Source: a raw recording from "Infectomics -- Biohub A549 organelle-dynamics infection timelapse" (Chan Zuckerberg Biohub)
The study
Live human A549 lung adenocarcinoma cells carrying fluorescent organelle reporters are filmed in 3D on Mantis, a combined label-free and light-sheet microscope, uninfected or infected with Zika or dengue virus. For this marker, uninfected control (8 fields) and dengue, MOI 5 (8 fields) are listed.

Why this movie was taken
It is one of many fields collected to follow organelles over time during infection; it was not chosen for what it shows. This field is from well B2, dengue virus at MOI 5. Top: light-sheet fluorescence, green = TOMM20 (mitochondria). A viral sensor (magenta) is listed, but this well shows only background there, so its cells appear to lack it; no channel reports which cells are infected. Bottom: label-free phase of the same field, one plane. 125 frames, 10 min apart, from 4 to 24.67 h after infection (taking the archive's 'hours post perturbation' as the first frame); virus was added before filming. 0.185 µm per pixel. Fluorescence is a projection that may not span the full cell depth, shown at gamma 0.7 with fixed contrast; the brightest parts can saturate. Bleaching, drift and focus are uncorrected. Other B2 fields may overlap this one.

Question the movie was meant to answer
Do mitochondrial distribution, shape or signal, and the cells' appearance in phase, change over this period after dengue virus exposure, and if so when and in which cells?

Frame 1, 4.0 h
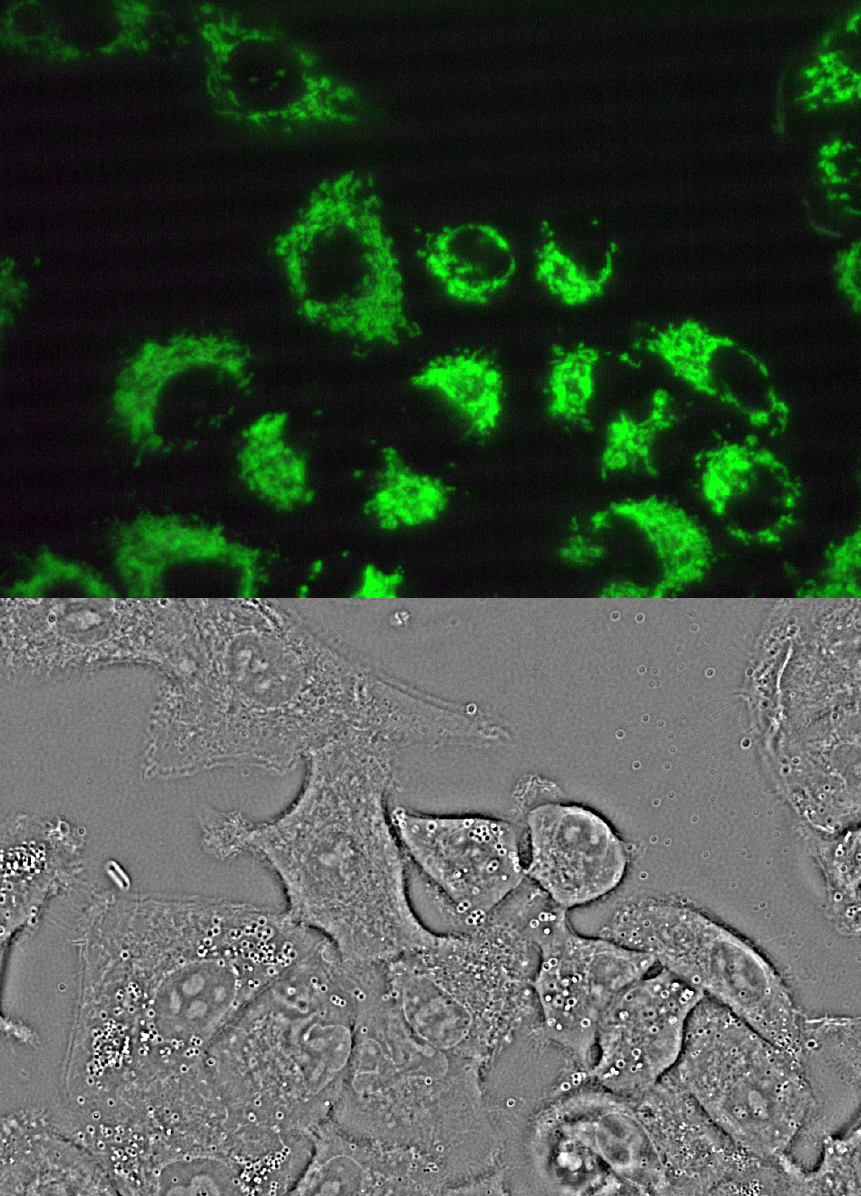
These A549 cells, a lung-derived epithelial line, carry labelled TOMM20, a receptor of the outer-membrane complex that imports proteins into mitochondria, so the reporter outlines the mitochondrial network. Mitochondria normally ride microtubules and continually fuse and divide, matching shape and position to the cell's energy and signalling needs; their surface also hosts MAVS, which relays RNA-virus sensing. Dengue enters by endocytosis and replicates on remodelled ER membranes. In other work its NS4B is reported to inhibit DRP1, which would favour elongation (reviewed in PMC13740668), while in A549 cells its protease is reported to cleave mitofusins and impair fusion (PMC4696832), so either direction of change is plausible here.

At 4 h, any infected cell is probably only beginning to translate and copy viral RNA, and nothing in this field identifies which cells those are. Mitochondria already gather around the nucleus as rings, one-sided crescents or compact clusters, with short tubules resolvable at their edges; in the thin, spread cells they form a looser, dimmer mesh. Most cells are attached, with clear nuclei and nucleoli. Several hold many refractile granules, probably lipid droplets, and one cell low in the cluster is rounded and bears large vacuole-like bodies, which could be stress, blebs or overlying debris; one frame cannot tell. With so little time since exposure, this diversity is best treated as the baseline, not as infection damage.

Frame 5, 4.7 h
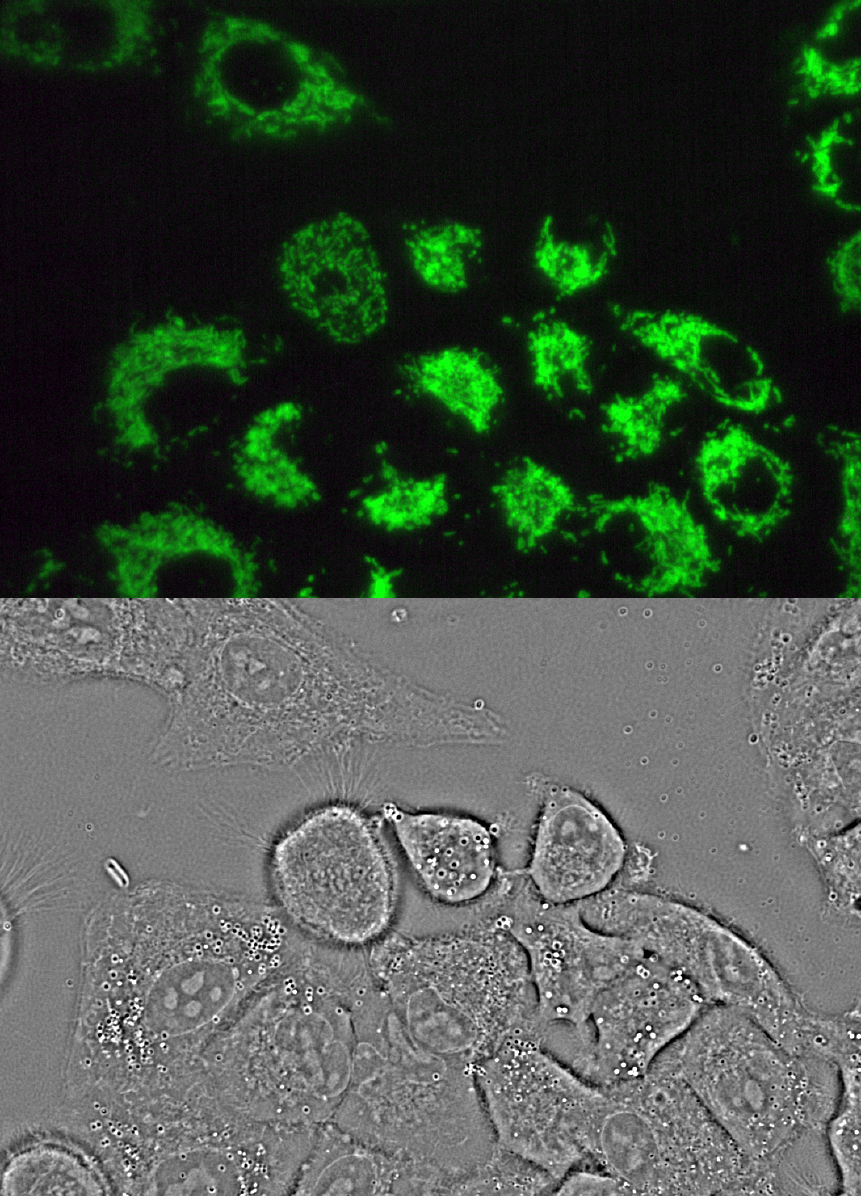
One large, spread cell at the top of the cluster has entered mitosis. It was still flat at 4.3 h, drew in its edges by 4.5 h and is now a tall, rounded cell tethered by fine retraction fibres. Its nuclear outline is gone, and a textured band across its middle is probably the chromosomes aligning. Its mitochondria have changed from a perinuclear mesh into short, separate pieces scattered through the cytoplasm, sparing a small central area. In other cells CDK1 activates DRP1 at mitotic entry, dividing mitochondria so both daughters inherit them, so this fragmentation needs no viral cause. Cells at the left and lower-left margins are also rounded, but their stage is unclear.

The small granule-bearing neighbour contracts, and its mitochondrial ring becomes a compact cluster. Low in the cluster, the vacuole-like bodies disappear by 4.2 h, and a spreading cell with an intact mitochondrial network occupies that place, so either the cell rounded only transiently or debris lay over it; no lasting damage is evident. Other cells keep their perinuclear arrangement.

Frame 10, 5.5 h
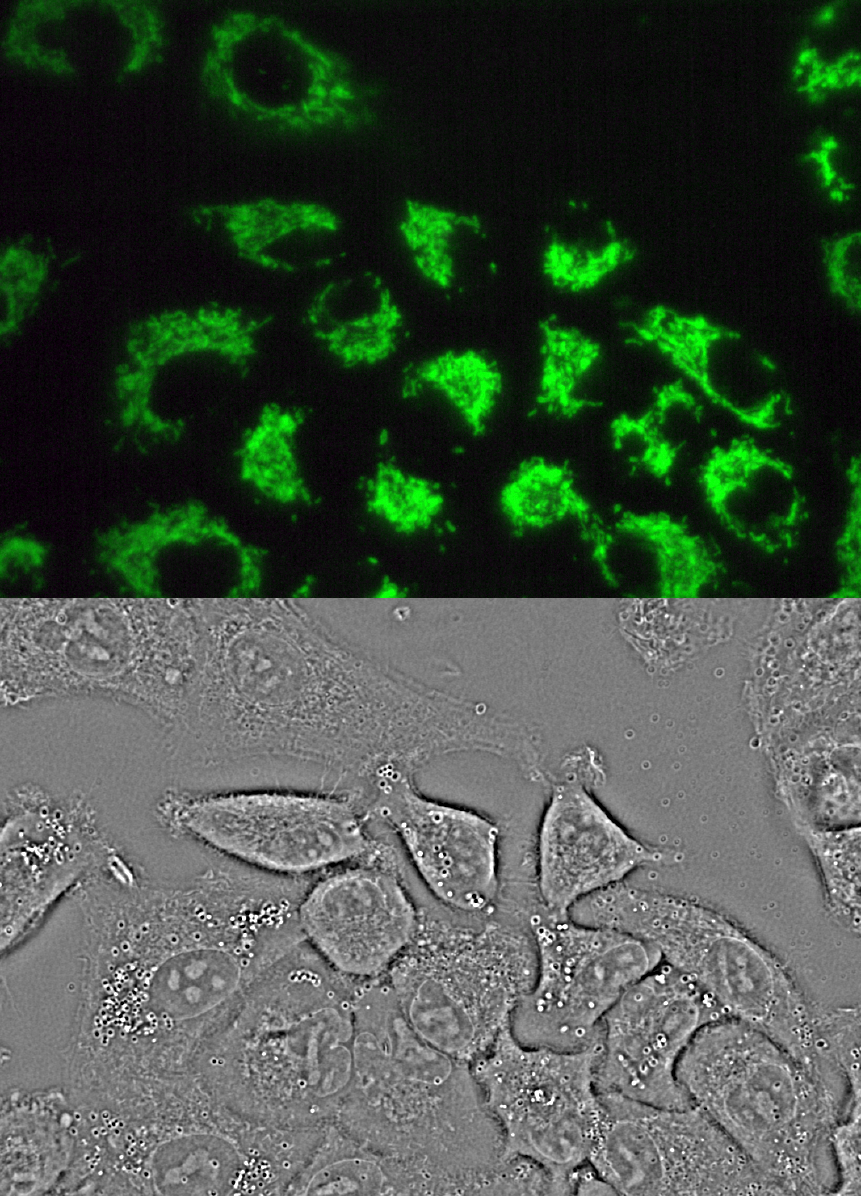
The mitotic cell completes division, supporting the earlier reading of its central band as aligned chromosomes: a furrow pinches the cell along that plane at 4.8 h, and two daughters are distinct by 5.0 h. The actomyosin ring probably drives this cleavage. Each daughter receives scattered mitochondria; by 5.2–5.5 h these gather into denser one-sided crescents or partial rings around dark, presumably nuclear areas. Microtubule reorganisation and renewed fusion probably contribute, although fusion itself is not resolved here. The upper daughter elongates and spreads while its sister stays rounder, so mitochondrial regrouping begins before both have flattened.

The rounded cells at the left and lower-left margins also respread, compatible with mitotic exit, but their divisions are not visible. Other interphase cells shift their edges and clusters modestly without sustained, field-wide fragmentation or elongation. The largest mitochondrial change thus follows cell division and gives no clear sign of a dengue effect at this early stage.

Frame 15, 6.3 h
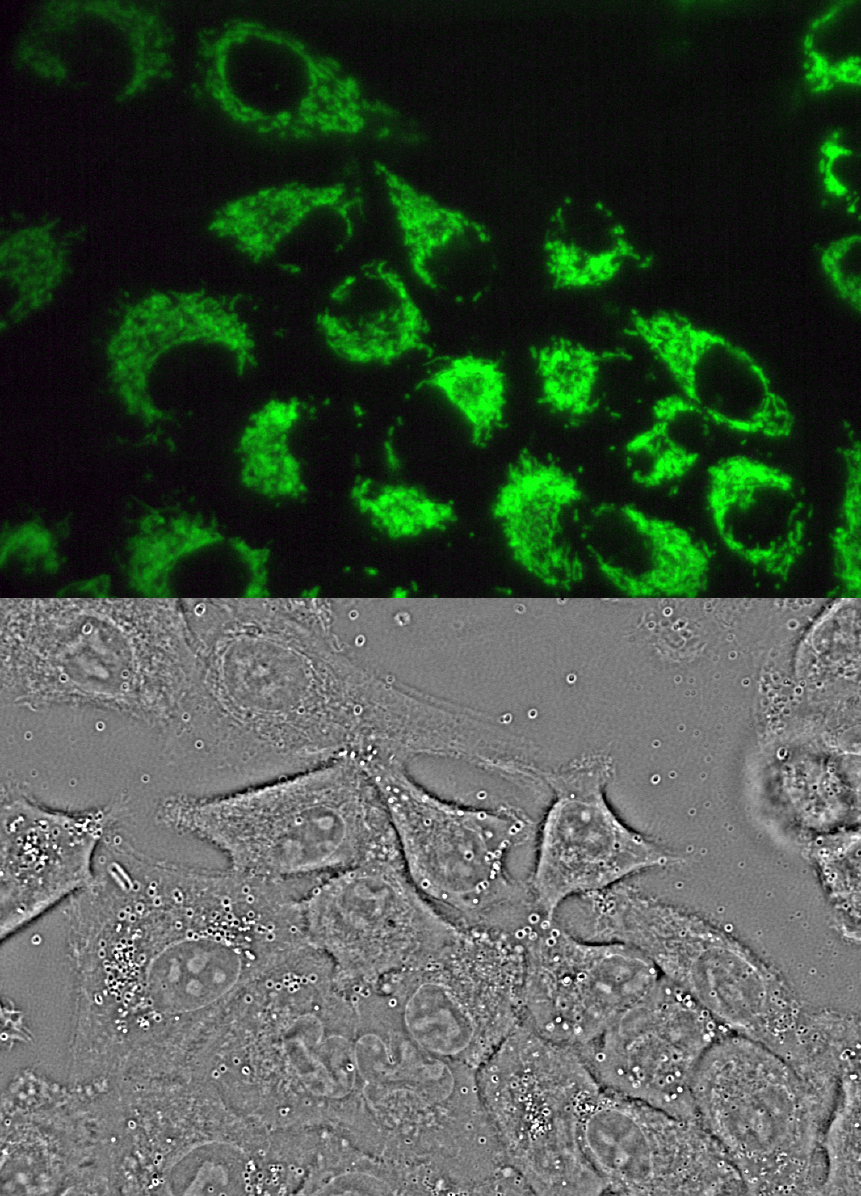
The two daughters complete their return to interphase shape about 1.3 h after division. The rounder lower sister, still domed at 5.5 h, puts out edges by 5.8–6.0 h and flattens, and both now show clear nuclei, with nucleoli distinct in the upper one. Renewed adhesion and actin-driven protrusion probably power this. Their mitochondria settle differently: the lower sister's crescent extends into a near-complete ring, while the upper's stays mostly on one side of the nucleus.

Two non-dividing cells show the same link between shape and organelle position. The granule-bearing neighbour re-extends, and its compact cluster opens into a network tapering into the new process. The contracted cell low in the cluster spreads from about 6.0 h, and its tight ball of mitochondria becomes a broad crescent. Their earlier compaction was therefore reversible, probably reflecting cell tension and microtubule layout rather than infection.

A tall, out-of-focus body appears at the right margin by 6.2 h; it could be a rounding cell or a detached one. Elsewhere the networks persist, with no shared dengue-like shift.

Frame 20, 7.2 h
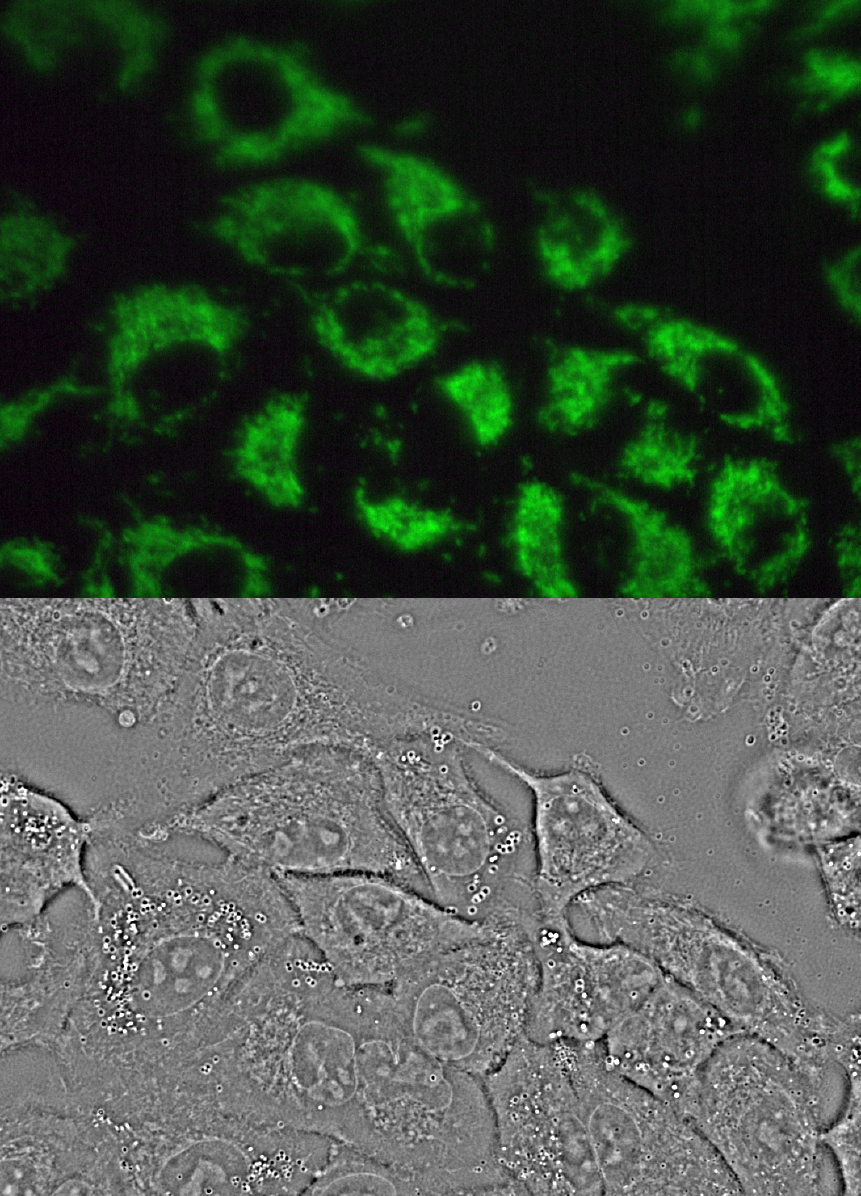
The cells keep remodelling their shape and contacts, and their mitochondria reposition with them while remaining a tubular network. The upper daughter broadens and meets the granule-bearing neighbour, closing much of the gap between them; its one-sided network now arches around more of the nucleus. The lower sister stretches out but keeps its ring. The isolated cell beside them redistributes mitochondria from a basket on one side of the nucleus into a fuller ring by 7.0 h, while a small cell deeper in the cluster does the reverse, its open ring gathering into a one-sided clump. Opposite moves in neighbours suggest local microtubule and tension changes, not a shared viral response.

Other cells extend in from the upper right and left margins by 7.0 h. The tall body at the right margin persists without visible division, leaving its identity open.

Distinct tubules are still resolved at 7.0 h; their simultaneous blurring and dimming in every cell at 7.2 h probably reflects light-sheet focus, not mitochondrial swelling or TOMM20 loss.

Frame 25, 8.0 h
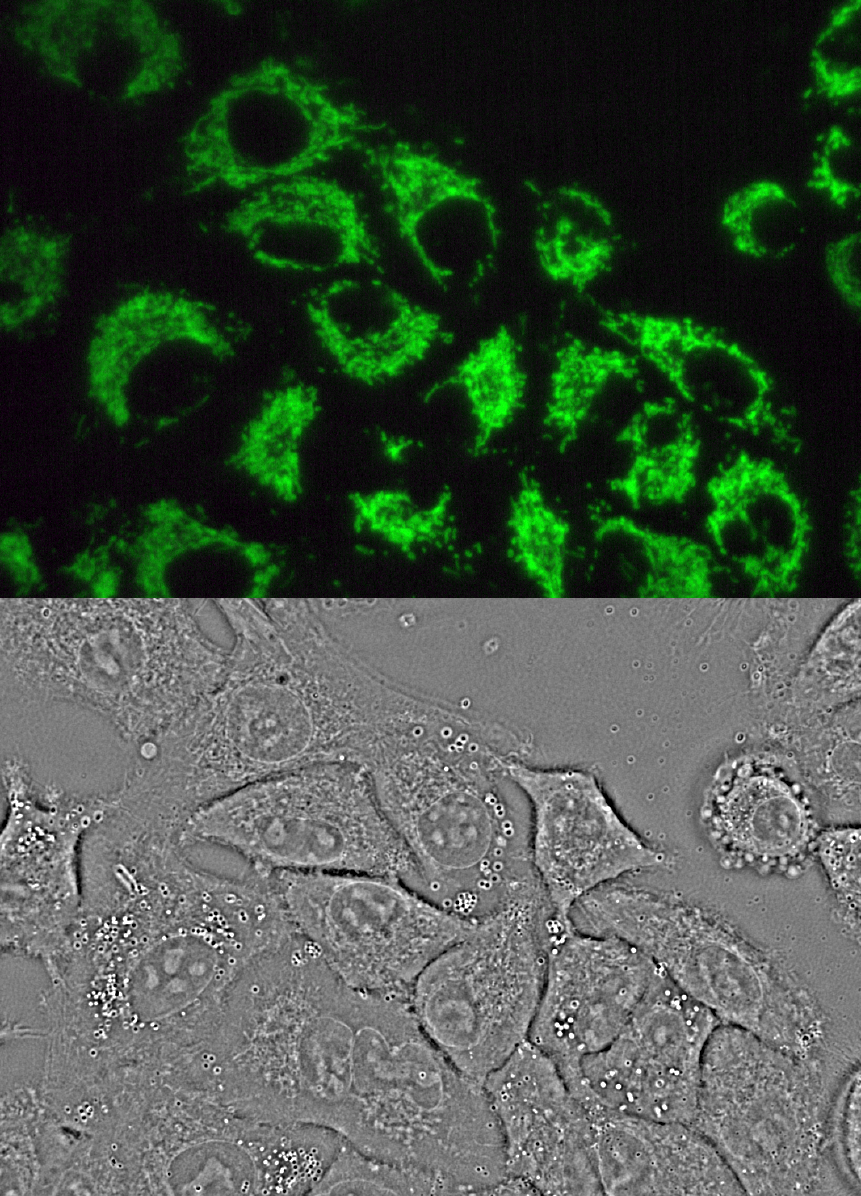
The tall body at the right margin settles and proves to be a whole, rounded cell. By 7.8 h it has come down into view with an intact nucleus and nucleolus, a mitochondrial crescent hugging one side of that nucleus, and a rim of beads that are probably surface blebs. The nuclear outline argues against metaphase. It could be reattaching, newly divided or stressed, and nothing here ties the blebbing to dengue.

Elsewhere cells withdraw as well as spread. The left-margin process shortens from 7.3 h, still holds some mitochondria at 7.5 h and has lost them by 7.7 h, so the organelles leave with the retracting process; the cell at the upper right pulls back out of the field. A central cell draws its edges into a compact polygon, yet its mitochondria stay clumped on one side with tubules reaching out. A granule-bearing neighbour extends a mitochondrial loop around its nucleus by 7.8 h.

Tubules resolve again in every cell from 7.3 h, confirming that the earlier blur was focus. There is still no shared fragmentation or elongation.

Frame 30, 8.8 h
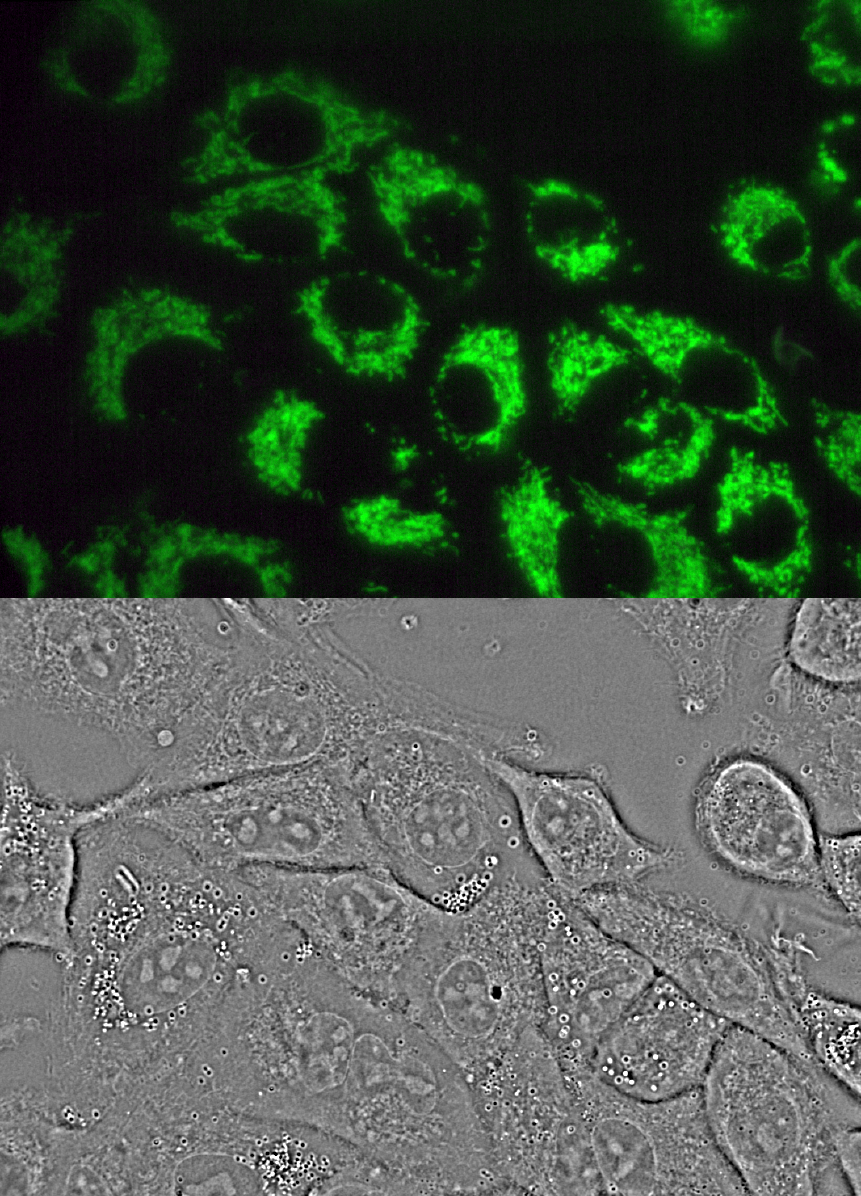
The rounded cell near the right margin stops blebbing for now. Its surface beads persist through 8.3 h, thin out by 8.5 h and are gone by 8.7 h, leaving a smooth oval cell with an intact nucleus. Its mitochondrial crescent widens around more of the nucleus, with tubules still resolved. This reversibility supports transient blebbing, probably driven by actomyosin pressure and ended by cortex repair, and argues against apoptosis at this moment.

In the middle of the cluster, the compact polygonal cell flattens as its sharp borders fade, and its dense clump unrolls within about 30 minutes into a thick crescent with thin arms around the nucleus. The separate, sharp-edged cell at the cluster's upper edge instead gathers mitochondria into a cap on one side of its nucleus. In the granule-bearing neighbour, granules beside the nucleus collect at the cell's lower tip, probably by microtubule transport.

These moves remain cell-specific, with no shared fragmentation or elongation. The left-hand cells look dimmer, but uninfected wells filmed the same way dim similarly by this time and are mostly dimmer on the same side, so this is imaging, not TOMM20 loss.

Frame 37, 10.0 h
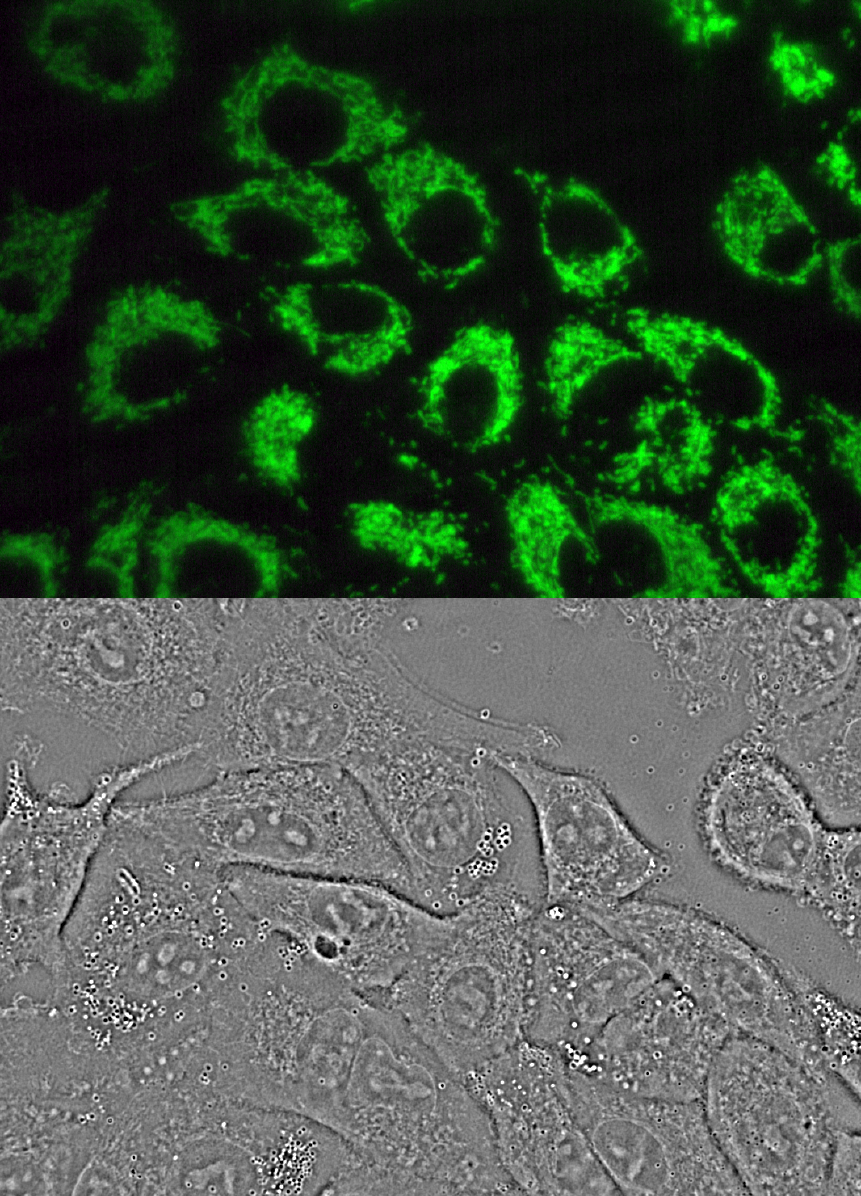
The rounded cell near the right margin blebs in bouts: beads line its surface again by 9.2 h and remain through 9.8 h, then thin at 10.0 h. Its nuclear outline and mitochondrial tubules persist while the crescent rearranges. This suggests recurring cortical blebbing in a living, poorly spread cell, probably driven by actomyosin pressure, rather than apoptosis under way; its trigger is unknown. The sharp-edged cell at the cluster's upper edge joins in briefly: beads cover its margin at 9.7–9.8 h and are gone at 10.0 h, with its mitochondrial cap and nucleus intact.

The rounded neighbour in the upper right corner instead flattens between 9.2 and 9.7 h, revealing a clear nucleus with mitochondria bunched beside it. In the cluster, the granule-rich cell loses its sharp border and its mitochondria loosen. Its upper-left, ring-bearing neighbour contracts into a sharp-edged, elongated shape, narrowing its ring; the dark body on it from 9.2–9.3 h could be a vacuole or attached debris. The left-margin cell extends a process, with mitochondria tapering into its base.

Short rods stand out at network edges at 10.0 h, but focus varied beforehand, so they do not establish fragmentation or a dengue effect.

